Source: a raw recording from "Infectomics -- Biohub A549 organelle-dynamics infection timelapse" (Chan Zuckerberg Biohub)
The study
Live A549 human lung adenocarcinoma cells carrying fluorescent reporters were imaged in 3D over time on Mantis, a combined label-free and light-sheet microscope. With this marker set, three conditions were filmed, 81 fields each: uninfected control (B2), Dengue virus at MOI 5 (B3) and Zika virus at MOI 5 (B4). The collection documents cell and organelle dynamics during infection.

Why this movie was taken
It is one of the Zika fields, not chosen for what it shows, so it may be uneventful. Left panel: fluorescence, green = CAAX-mScarlet (plasma membrane), magenta = H2B-IFP (nucleus). Right panel: label-free phase of the same field, one plane. No channel reports which cells are infected. 11 frames, 120 min apart, from 5 h to 25 h after infection (taking the archive's 'hours post perturbation' as the first frame); no clock is printed. 0.260 µm per pixel. Fluorescence is a projection that may not span the cells' whole depth, shown with gamma 0.7 and fixed contrast; the brightest parts can saturate. Bleaching, drift and focus are uncorrected. Fields of one well can overlap, so they are not independent replicates.

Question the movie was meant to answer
How, if at all, do the shape, membrane, nuclei and number of cells in a Zika-exposed culture change between 5 h and 25 h after infection?

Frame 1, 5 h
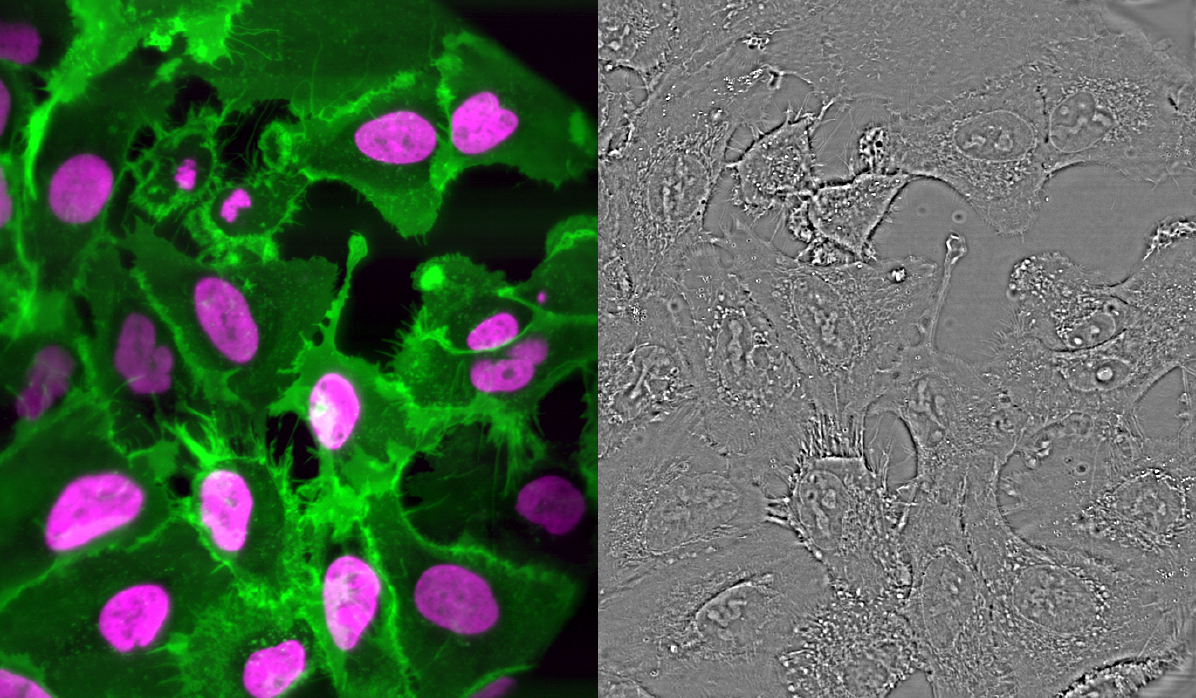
These are A549 lung adenocarcinoma cells growing as a loose epithelial sheet. CAAX-mScarlet, held in the inner leaflet by its lipid anchor, outlines the plasma membrane, while H2B-IFP reports chromatin. Such cells normally spread, crawl into gaps and divide. Zika virus enters by endocytosis and, in other work, gathers remodelled ER into replication compartments beside the nucleus [PMC10754076]; in A549 cells infected at MOI 1, rounding began to register at about 24 h [PMC9431523]. The experiment asks whether any of that alters these cells by 25 h. No marker identifies infected cells, so exposure cannot be equated with infection.

At 5 h the culture looks largely healthy. Most cells are flat and well spread, with smooth oval nuclei and distinct nucleoli in phase. At least two nuclei are lobed, one of them with dim H2B, and one lower cell is already coarsely granular, so neither trait needs a late viral effect. Filopodia and retraction fibres bristle where cells meet or border gaps, and one cell extends a long process with a bulbous tip into open space, either a protrusion or a tail left by movement. Two small neighbouring cells carry compact, irregular chromatin about 15 µm apart and are probably daughters finishing mitosis, although dying cells with condensed nuclei remain possible; decondensation and respreading would settle it. I see no widespread rounding or perinuclear vacuolation, as expected this early.

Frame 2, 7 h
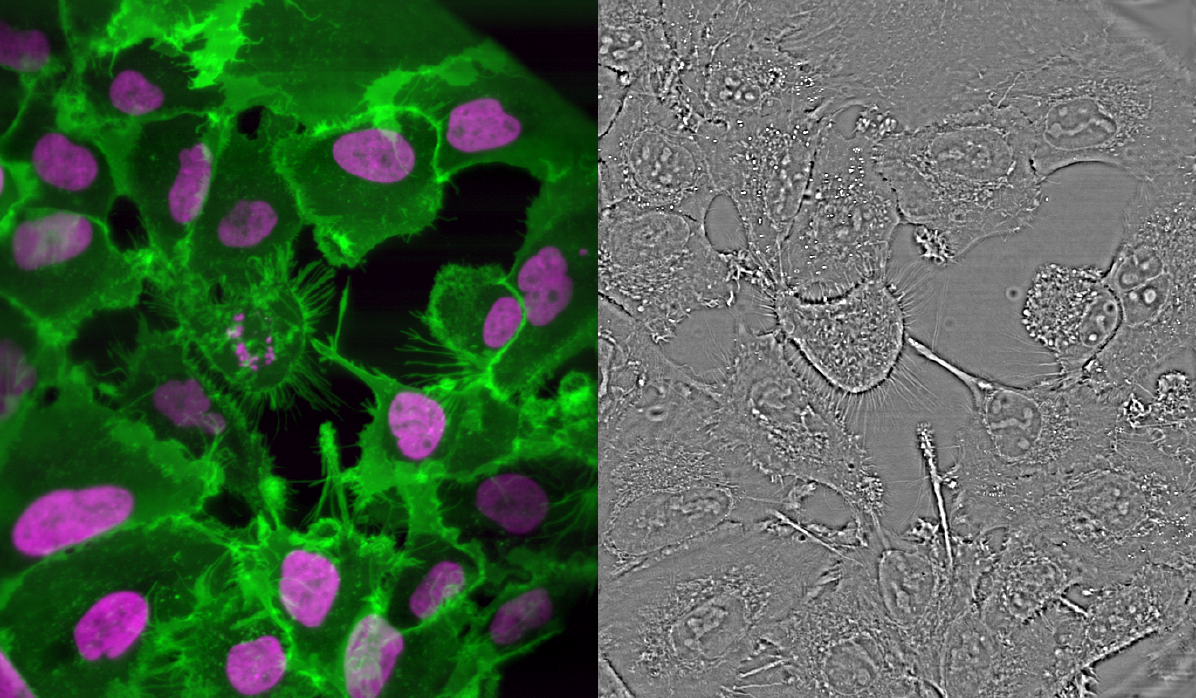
The culture is still cycling and crawling at 7 h. Where the two small cells with compact chromatin sat, there are now two well-spread cells with smooth oval nuclei, which favours daughters leaving mitosis over dying cells. Just below them, another cell has entered division, probably the one with the elongated nucleus at 5 h. Its H2B has condensed into separate clumps in an open, ring-like array and phase shows no nuclear outline, most consistent with prometaphase. It has drawn in its edges, leaving radial retraction fibres that probably mark its former adhesions and anchor it.

Toward the lower right, a flat cell with a large nucleus (about 320 µm²) has probably divided since 5 h: two nuclei of about 135 µm² each, some 22 µm apart, now occupy its place in thicker, granular cells with retraction fibres. The whole division fell between frames, so entry of a neighbour from the field edge is not excluded.

The cell with the long process has moved about 22 µm away from the upper gap, and the process now points behind it with a thin thread still attached, which suggests a trailing tail. On the right, a compact cell and its lobed-nucleus neighbour have rearranged; a small H2B body beside the latter persists, probably a micronucleus. None of this is specific to Zika, and I see no clear death.

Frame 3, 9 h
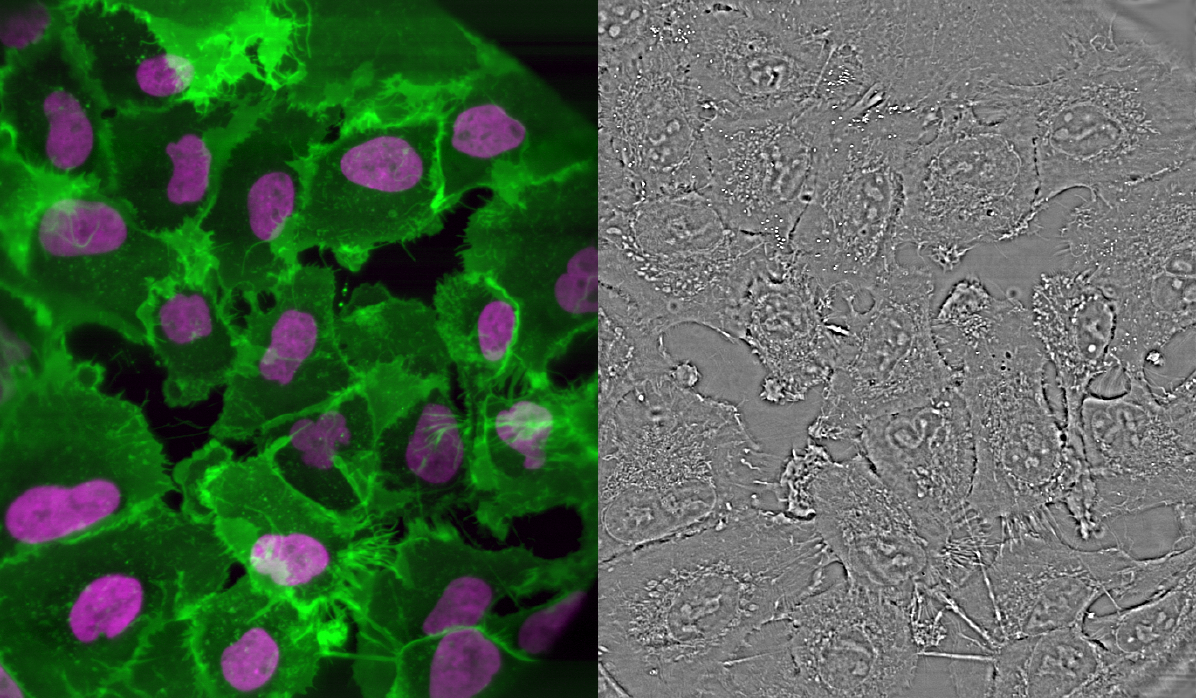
The prometaphase cell has left mitosis and its surroundings have respread. The clumped chromosomes and halo of retraction fibres are gone, and two interphase nuclei in flat cells now lie in that area. They are probably the daughters, since the local nuclear count is up by one, but neighbours have moved too far between frames to be certain. If so, this cell separated its chromosomes, decondensed its chromatin and readhered within two hours, so the division machinery was working.

Broad lamellae have advanced into the central gap, and the long process has been drawn in or lost. A few CAAX-mScarlet puncta sit where its thread was, probably membrane shed as it retracted, which supports a trailing tail. A gap to the left has widened, so cells are redistributing as well as spreading. Membrane crossing several nuclei suggests overlapping neighbours. Nucleoli remain distinct, and I see no general rounding, vacuolation or death attributable to Zika.

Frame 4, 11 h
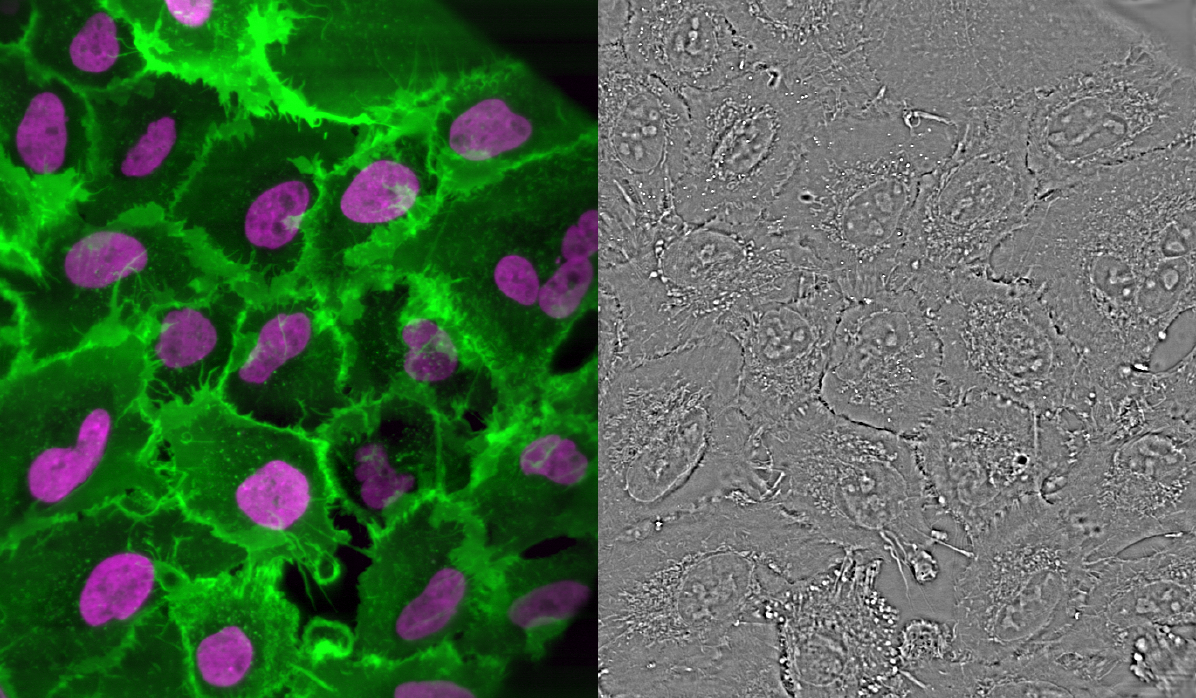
The sheet has largely closed its gaps by 11 h. Lamellae now fill most of the central and left-hand openings, and CAAX-mScarlet forms sharper, nearly continuous lines where cells abut, probably from ruffled or overlapping margins rather than new membrane.

One cell shows how this happened: its bright nucleus moved about 16 µm up toward the former central gap, its front broadened, and its rear left curled retraction fibres over a newly opened space. Its neighbour with the dim, lobed nucleus stays spread and keeps that shape, so the lobing is not a passing mitotic stage.

The cell below has thickened in phase, with a refractile, granular border and a rounded membranous body beside it, but its nucleus is smooth. It may be retracting, preparing to divide or under stress; the next frame should help. Near the right edge, three nuclei crowd together in one broad territory. One of them probably belongs to the compact cell that had its own membrane border at 9 h: H2B brightness and nuclear area nearly match, and it lies about 14 µm away. That cell has probably flattened over or under its neighbour, though fusion is possible. I see no clear mitosis, death or widespread vacuolation, so nothing points specifically to Zika.

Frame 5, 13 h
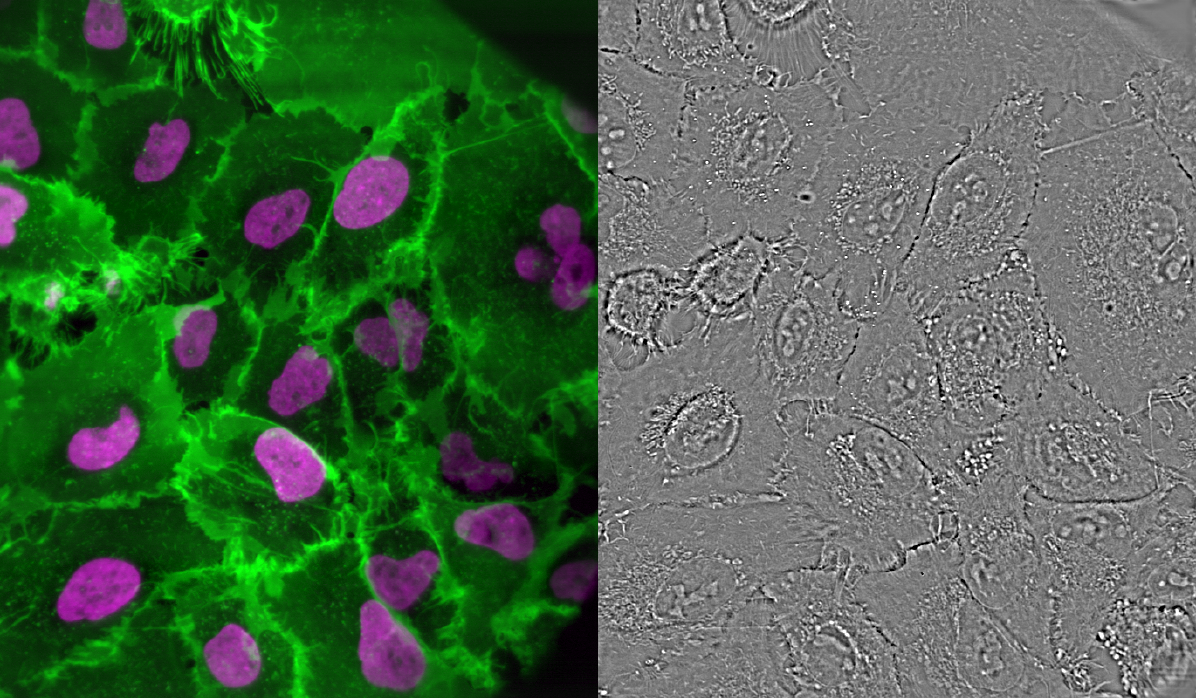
Division continues at 13 h. On the left, the cell with a large oval nucleus has probably divided: that nucleus is gone, and two small, thick cells with compact H2B sit side by side among retraction fibres, their chromatin about 15 µm apart. Their pairing favours late-mitotic daughters over dying cells, though the projection may miss part of their chromatin; respreading would settle it. At the top edge, another cell has rounded up, leaving long radial fibres on the substrate. It is probably entering mitosis, but its chromatin is largely out of view.

The thickened, granular cell of 11 h has flattened again, its nucleus still smooth, so its retraction was reversible. Neighbours have moved into the gap beside it, and the dim, lobed nucleus has probably shifted about 24 µm toward the right. The three crowded nuclei near the right edge have clustered more tightly within one broad, flat territory with no membrane between them. That favours a multinucleate cell, but one nucleus has partly faded from the projection and so lies at another depth, which leaves overlap possible. I still see no clear Zika-specific damage.

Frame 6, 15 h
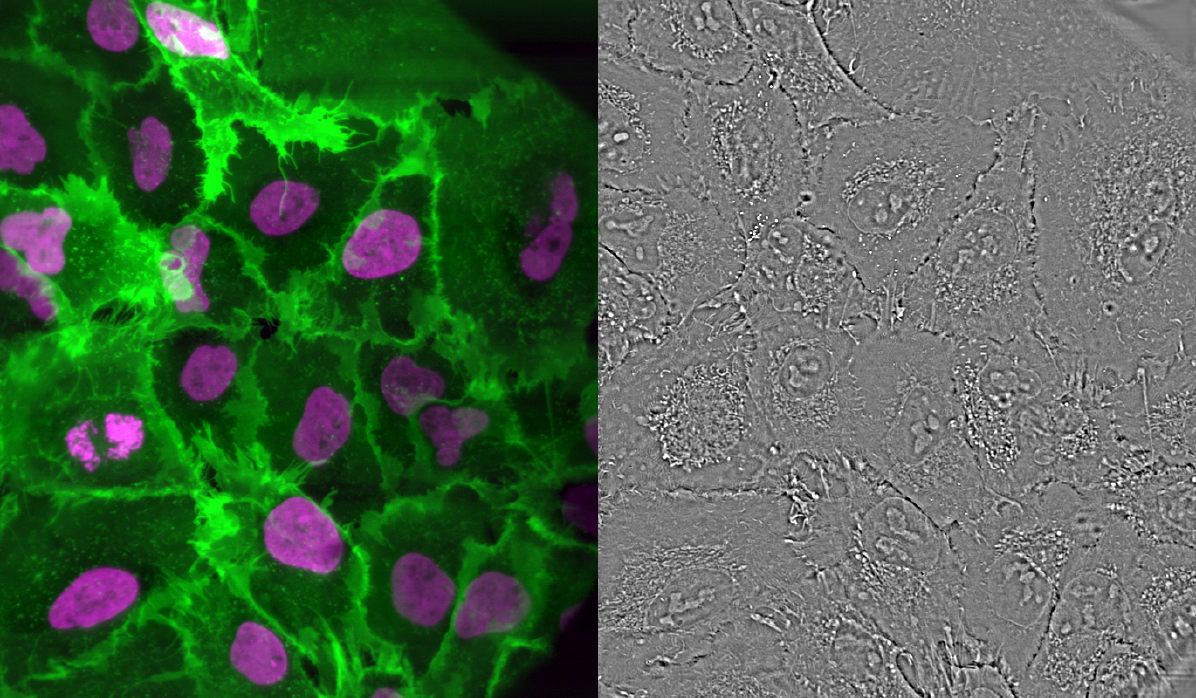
A new cell has entered mitosis. The left-hand cell with a bent interphase nucleus at 13 h now carries bright, clumped H2B in two unequal masses, and phase shows no clear nuclear outline or nucleoli. The masses are ragged and the cell remains spread, which favours prometaphase in a poorly rounded cell, with the split perhaps inherited from the bent nucleus. Early anaphase is possible. Apoptotic fragmentation is less likely without shrinkage or blebbing.

The compact pair above it has respread, supporting the reading of late-mitotic daughters. Two irregular interphase nuclei now occupy that area: one at the left carries a bud and lies partly under the bright cell, the other is waisted and sits beneath that cell's front. Both have about the H2B brightness of the mother, so they are probably the daughters, re-formed with abnormal outlines. The dim, lobed nucleus is a separate cell farther right.

The rounded cell at the top has also flattened, sending bright lamellae over or between its neighbours. It probably divided, with a sister out of view, but only one new nucleus shows. In the broad territory near the right edge, two nuclei have lined up while the third has almost faded from the projection, so multinucleation and overlap both remain possible. Granules gather beside some nuclei, but I see no clear vacuolation or death attributable to Zika.

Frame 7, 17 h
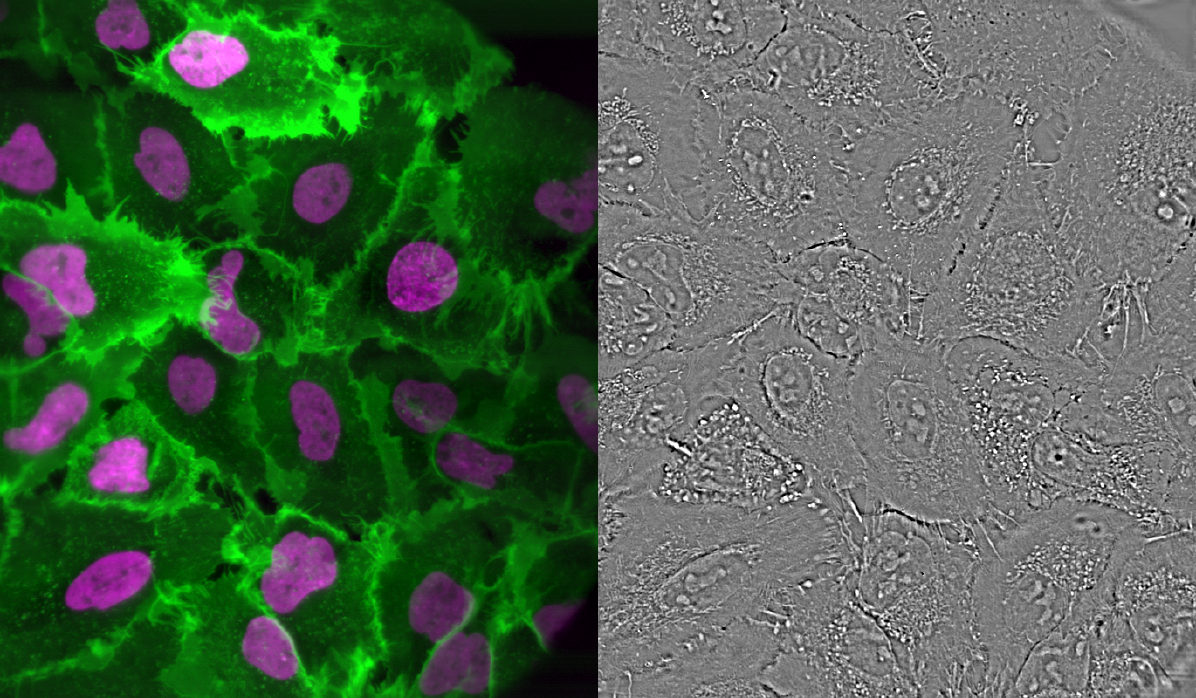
The left-hand mitosis has probably finished. Two separate interphase-like nuclei, with membrane between them, now occupy the area of the cell with two clumped H2B masses, which favours division over fragmentation. The likely daughters are re-entering interphase unevenly: one is flat with an elongated nucleus, while the other remains small, thick and granular, with brighter, compact H2B, retraction fibres and small gaps around it. It may simply be respreading later, though stress is possible.

To the right, a cell's large oval nucleus has become rounder, with mottled H2B and nucleoli now hard to see in phase. That suggests prophase, if focus is not the cause. The waisted nucleus, probably a daughter of the 13 h pair, is now drawn into a dumbbell, with the bright neighbour's fingered membrane front lying across its waist; its likely sister at the left still carries a bud. Both are misshapen, so uneven re-formation after mitosis may contribute as well as overlap or crowding. The dim, lobed nucleus is a different cell, among the granular cells to the right. At the top, the bright cell has spread a broad lamella to the right. I see no definite death or widespread vacuolation that points to Zika.

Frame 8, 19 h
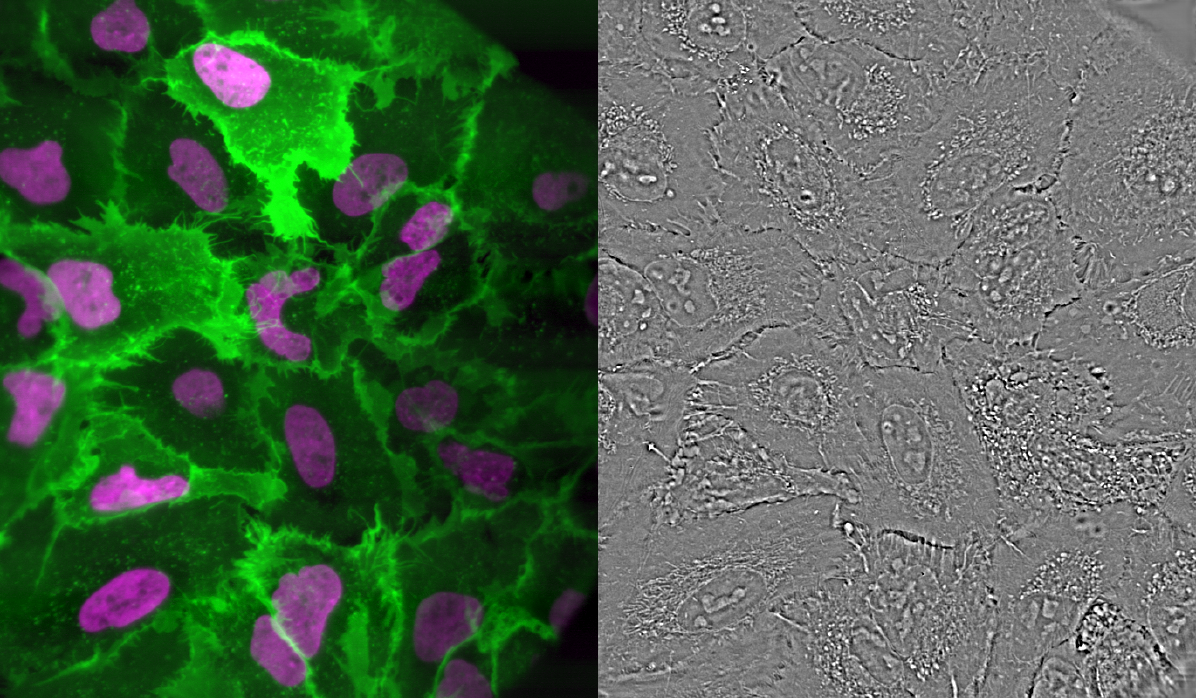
The cell suspected of prophase at 17 h has almost certainly divided. Two smaller nuclei with fairly bright H2B now replace its single round, mottled nucleus, with CAAX-mScarlet membrane between them and nucleoli visible in phase; their summed H2B is close to the mother's. Mitosis and nuclear re-formation therefore fit within two hours, though the virus may not have infected this cell.

The small granular cell on the left is respreading: its nucleus has lengthened and a process reaches to its right, making delayed post-mitotic spreading more likely than death. The bright upper cell has sent a narrow protrusion about 20 µm downward over or between its neighbours. The dumbbell nucleus, probably from the 13 h division, has moved about 14 µm to the right and bent into a horseshoe, while fine membrane folds or fibres cross it; crowding and migration forces probably deform it.

Granules remain dense in the two-nucleus area to the right, where the dim, lobed nucleus sits, and a refractile, granular patch has appeared near the lower right edge. That patch could be retraction or stress, but I see no matching condensed H2B, so death is not established.

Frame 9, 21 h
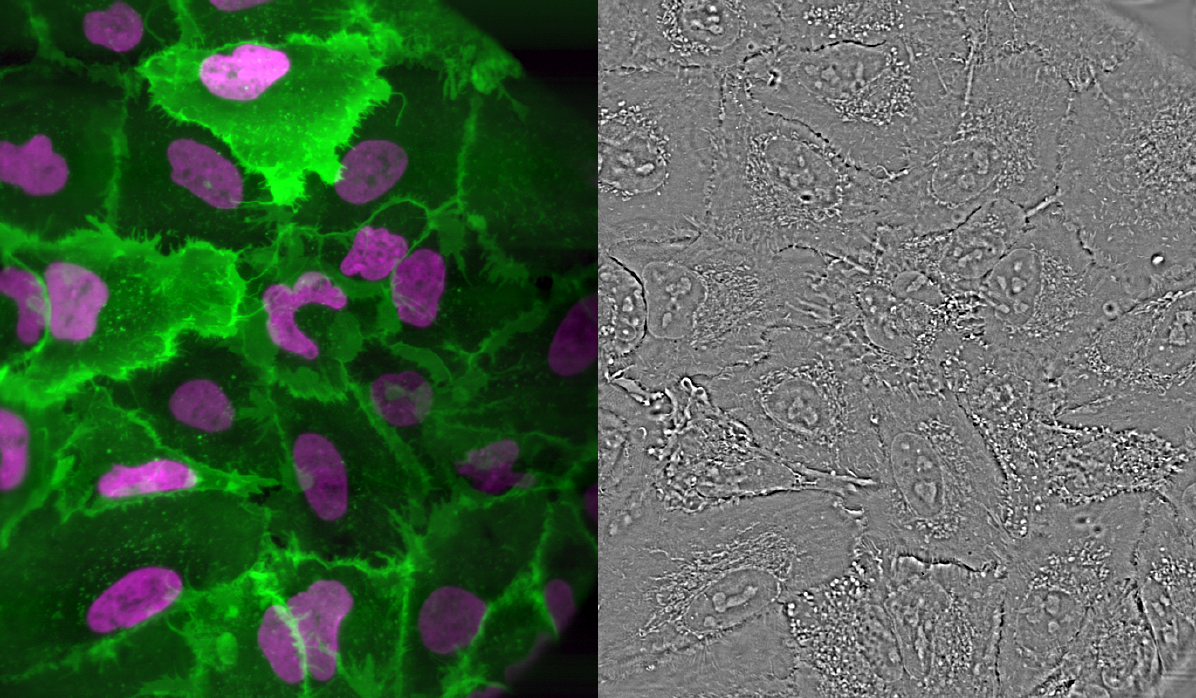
The daughters from the 17–19 h division are flattening and settling into interphase. Their nuclei have turned from a tight stack to side by side, still about 15 µm apart, and both are larger, by about 40% in combined area. One is oval with clear nucleoli in phase; the other is lobulated, perhaps squeezed by its crowded neighbours or unevenly re-formed after mitosis.

The horseshoe nucleus has kept its form and curved further, although the fine membrane lines across it have largely gone. That weakens overlying membrane as its main cause; internal cytoskeletal forces, an abnormal lamina or faulty re-formation after the likely 13 h division are possible.

Protrusions remain reversible: the bright upper cell has partly withdrawn its narrow extension. The small granular cell has also narrowed its rightward process and stays thick, with refractile ruffles or blebs, so its respreading has stalled. Its nucleus is smooth, arguing against apoptosis for now. The refractile patch at lower right has mostly dispersed, while another lower cell looks more granular. I see no clear mitosis, death or Zika-specific change.

